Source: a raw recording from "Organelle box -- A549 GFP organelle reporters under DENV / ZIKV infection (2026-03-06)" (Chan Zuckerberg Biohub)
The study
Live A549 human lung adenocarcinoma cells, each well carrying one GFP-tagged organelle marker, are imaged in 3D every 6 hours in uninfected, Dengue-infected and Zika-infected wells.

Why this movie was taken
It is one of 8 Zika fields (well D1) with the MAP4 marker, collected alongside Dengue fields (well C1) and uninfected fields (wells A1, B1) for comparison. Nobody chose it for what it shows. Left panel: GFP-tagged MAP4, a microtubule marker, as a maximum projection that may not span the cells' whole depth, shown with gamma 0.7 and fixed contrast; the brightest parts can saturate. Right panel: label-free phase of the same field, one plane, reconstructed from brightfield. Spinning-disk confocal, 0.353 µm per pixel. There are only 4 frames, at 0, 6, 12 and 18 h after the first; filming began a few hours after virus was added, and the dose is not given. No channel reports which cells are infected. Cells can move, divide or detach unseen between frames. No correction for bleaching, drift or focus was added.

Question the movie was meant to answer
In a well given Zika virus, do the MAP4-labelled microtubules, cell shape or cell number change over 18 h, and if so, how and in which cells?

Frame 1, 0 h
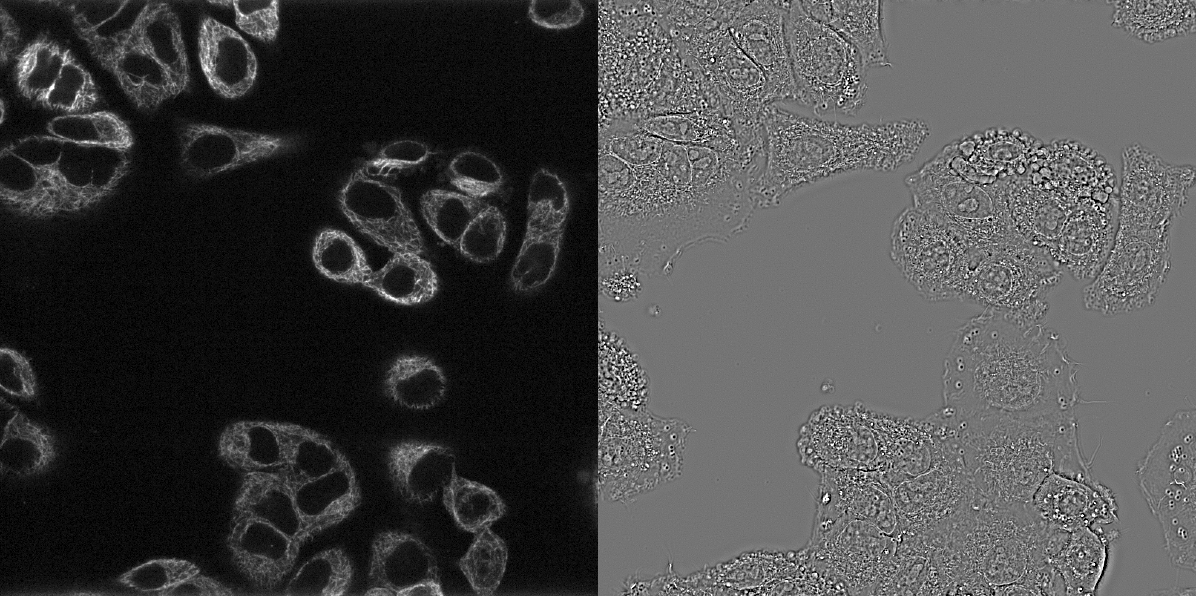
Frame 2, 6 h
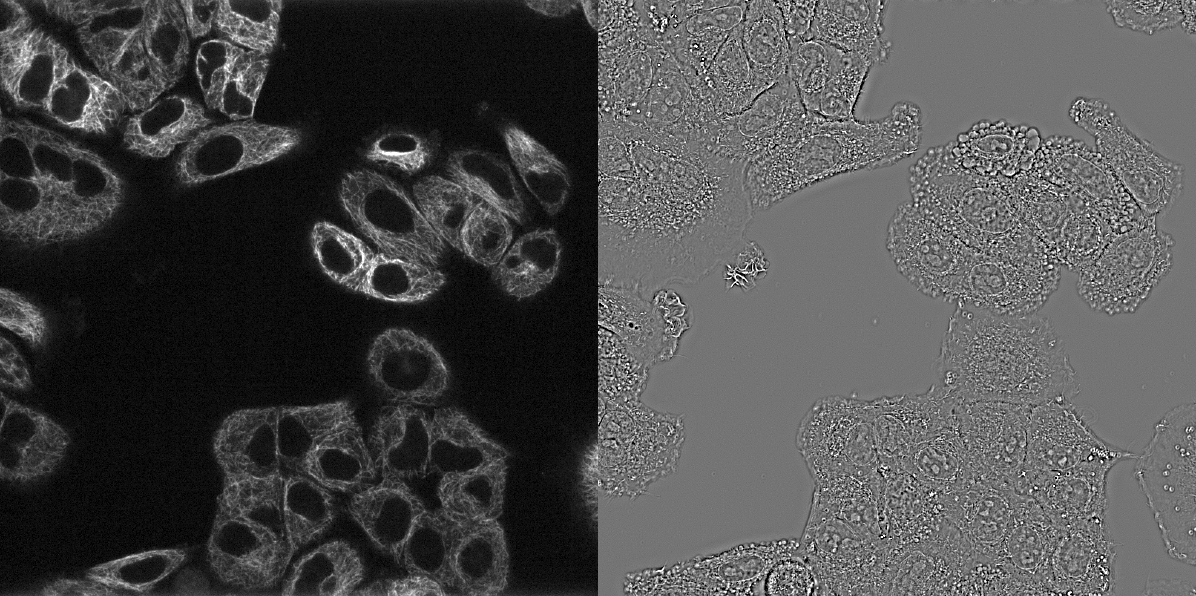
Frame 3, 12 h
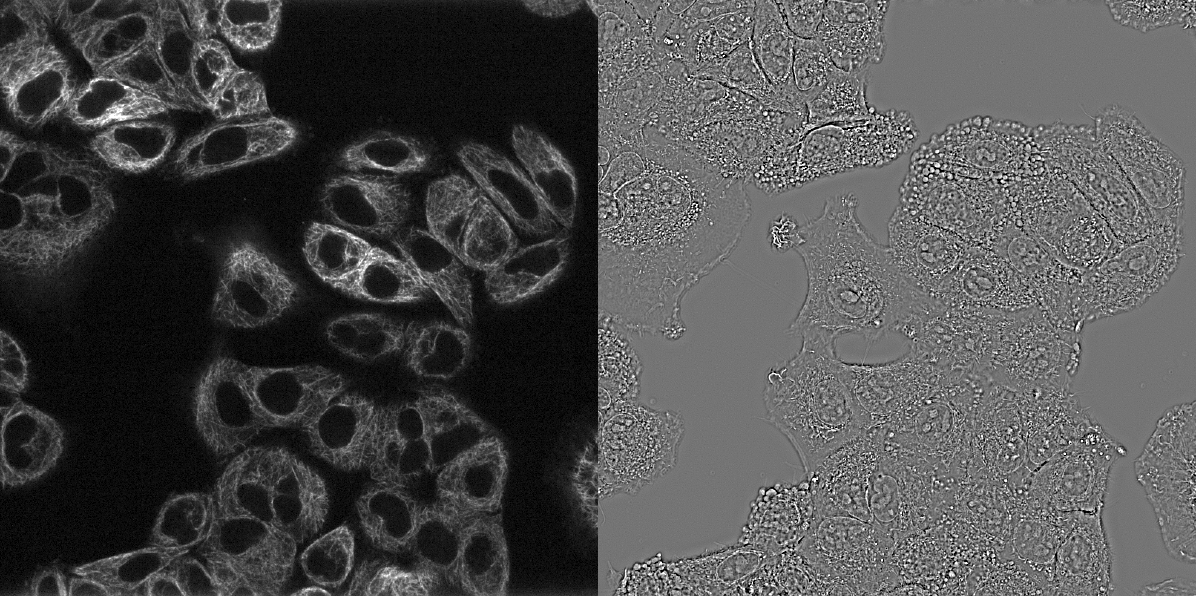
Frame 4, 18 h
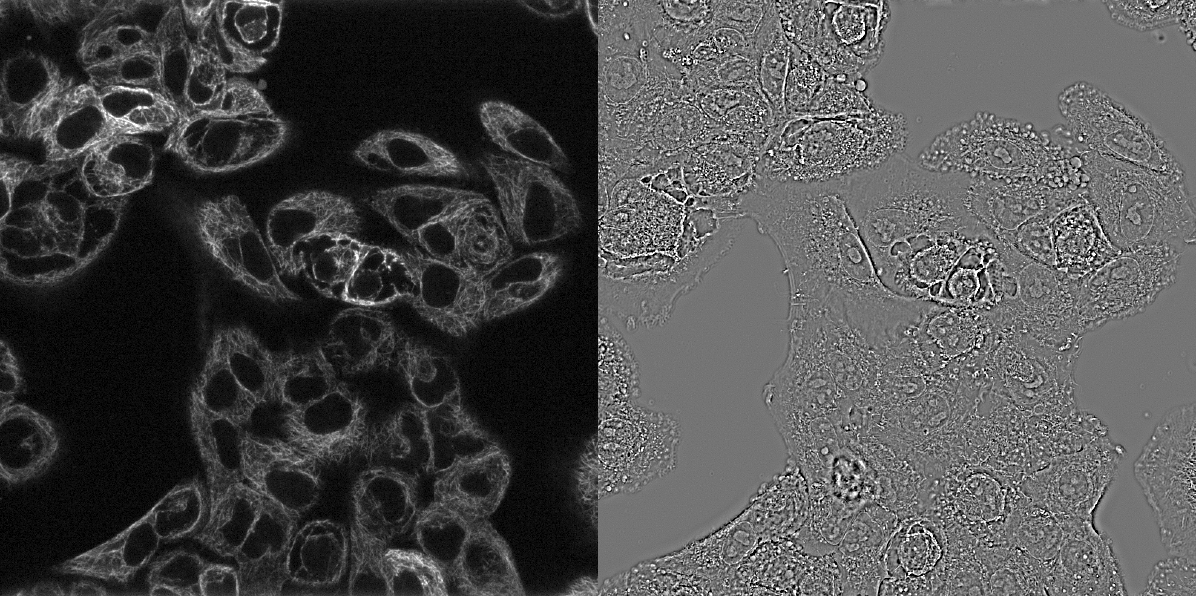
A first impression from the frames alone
Adjoining cells open large MAP4-free compartments, with microtubules squeezed into thick partitions. At 12 h both cells still hold filamentous networks. By 18 h angular to rounded MAP4-free compartments fill much of their cytoplasm, and the remaining MAP4 forms bright walls between them. Phase outlines the same spaces with strong edges, so probable vacuoles have displaced polymer rather than label being lost. In other cells Zika is known to swell ER into vacuoles (PMC6971992). Both cells change within one interval while neighbours keep fine meshworks. They were joined by a MAP4-filled neck at 0 h, so shared lineage, shared infection or cell-to-cell spread could explain the pairing. The bright walls could be bundled microtubules or simply crowded ones.

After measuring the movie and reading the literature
Zika-exposed lung cells fill with large vacuoles
Between 12 and 18 hours of filming, two touching lung cells in a Zika-treated well filled with large clear spaces that confined their microtubules to rims and partitions; seven cells in two of three Zika fields looked like this at 18 hours, and none in two uninfected fields and one Dengue field, although one Dengue cell had a single similar space.

What cannot be tested comes first: no channel marks infection, ER or any vacuole membrane, no z-sections are available, and every Zika field is one well. Cause and organelle are therefore inferred.

What is seen is sound. In both of two adjoining A549 cells an ordinary microtubule network at 0, 6 and 12 h gives way by 18 h to large MAP4-free spaces. The dark fraction of the pair rises from 24%, essentially nuclei, to 46%, whichever of three outlines is used. The label-free panel independently shows the spaces as smooth areas with sharp rims round rounded nuclei. Projection, focus or saturation could not readily make them, and they lie within a continuous MAP4 rim, which argues against gaps between cells. They are most likely vacuoles.

Three parts of the first account fail or stay open. Whether polymer was displaced or lost cannot be decided: projected signal falls about 30% in the outline, but windows of that size vary as much across all fields. The 'thick bright walls' are no brighter than the earlier network, so there is no sign of bundling. And the pair is not exceptional: this field holds 4 such cells, so pairing says little about lineage or spread, and no chance test was made.

Scoring shuffled quarter-fields at 18 h, with the key opened afterwards, gave 7 definite cells in 2 of 3 Zika fields and none in 2 uninfected fields or 1 Dengue field. ZIKV_3 had none, only 3 cells with single crescents. I had already seen the fields, so masking was partial. Against Zika specificity, one Dengue cell has an unmistakable large smooth MAP4-free space; uninfected2_0 and DENV_6 also hold cells with many small round vacuoles. An automated detector agrees in direction at 18 h (1.9-5.3% in Zika; 0.2-0.5% otherwise) but is imperfect, and one uninfected field reached 1.3% at 12 h.

The best explanation is virus-associated cytoplasmic vacuolation (about 75%), probably of the ER (about 60%). The nearest paper opened, PMC6971992, reviews massive ER-derived vacuolation in Zika-infected cells; infected myoblasts and neural progenitors show similar vacuoles. What is left as new is modest: a live microtubule view in A549 cells. In 1 of the 2 pair cells a filamentous patch beside the nucleus persists, perhaps the microtubule cage described in Zika-infected A549 cells (PMC13288479); that link is untested. The record has no paper.

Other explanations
1) Gaps between retracted or overlapping cells: about 7% for the pair, higher for single crescents elsewhere. Against: continuous MAP4 rim, little change in outline area, partitions within each cell. Z-sections are needed and not available.
2) Vacuoles of non-ER origin (endolysosomal, macropinosomes, mitochondria): about 30%; untested, no marker.
3) Stress, well or crowding effect unrelated to virus: about 20%. For: one Zika well; vacuolated cells of another kind (small, round) in uninfected2_0 (1) and DENV_6 (2 quarter-fields scored, probably one cell cut by the boundary). Against: 0 definite cells and 0 crescents in 2 uninfected fields. High label alone is unlikely, since dim cells are also affected.
4) Focus, projection, saturation or display: under 3% for the presence of the spaces, but see (a) and (b): projection could produce the apparent fall in signal and the apparent walls.
5) Shared lineage or cell-to-cell spread: cannot tell. A neck is seen at 0 h, no division was filmed, and no adjacency test against chance was made.

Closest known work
Nearest opened: PMC6971992 (passages), a review stating that time-lapse and electron microscopy showed extensive ER-derived vacuoles in Zika-infected cells ending in paraptosis-like death (citing Monel 2017 EMBO J, which I could not find or open). Same: massive vacuolation. Differs: no live microtubule view in the passages read. 
PMC13288479 (opened, passages): Zika/West Nile in A549; microtubule cage around clustered replication vesicles and nucleus by 24 h; cage fragmenting by 60 h for West Nile. Same cells, virus and cytoskeleton; no 'vacuol' hit in the passages returned.
PMC9555206 (opened, passages): Zika vacuoles in neural progenitors; says the earlier report used HeLa, fibroblasts and astrocytes.
PMC7508361 (opened, passages): paraptosis-like vacuolation in Zika-infected myoblasts, TEM at 48 h.
PMC4018392 (opened, passages): tick-borne encephalitis virus, vacuolation and dilated ER in Caco-2, with actin rearrangement.
PMC9431523 (opened, passages): Zika in A549, impedance falls from about 24 h with rounding; vacuoles not mentioned in the passages returned.
PMC7697661 (abstract only): vacuoles in infected neural progenitors.
Left as new: only a live microtubule-label view of such vacuolation in A549.

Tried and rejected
My own first reading that MAP4 signal fell specifically in the pair was dropped: the window null shows falls of this size in 5-7% of windows in Zika fields, 1-4% in uninfected and 6% in Dengue; windows overlap and cells move, so this null is rough. My first wording that all three Zika fields showed the form was narrowed: ZIKV_3 has only single crescents. My first statement that none was seen in Dengue was narrowed.
Field-wide MAP4-hole fraction is highest in DENV_6 (0.24 at 12 h; 0.205 at 18 h, against Zika 0.13-0.17), so it does not isolate the phenotype. High-phase fraction at 18 h is 0.28, 0.22, 0.30 in Zika and 0.17, 0.12, 0.14 in the others, but uninfected2_0 has 0.22 at 6-12 h. The hole detector has false positives and misses. The masked scoring was one scorer who had already seen the fields unmasked, so it is not fully blind; scores were written down before the key was opened. PMC4064686 was irrelevant.

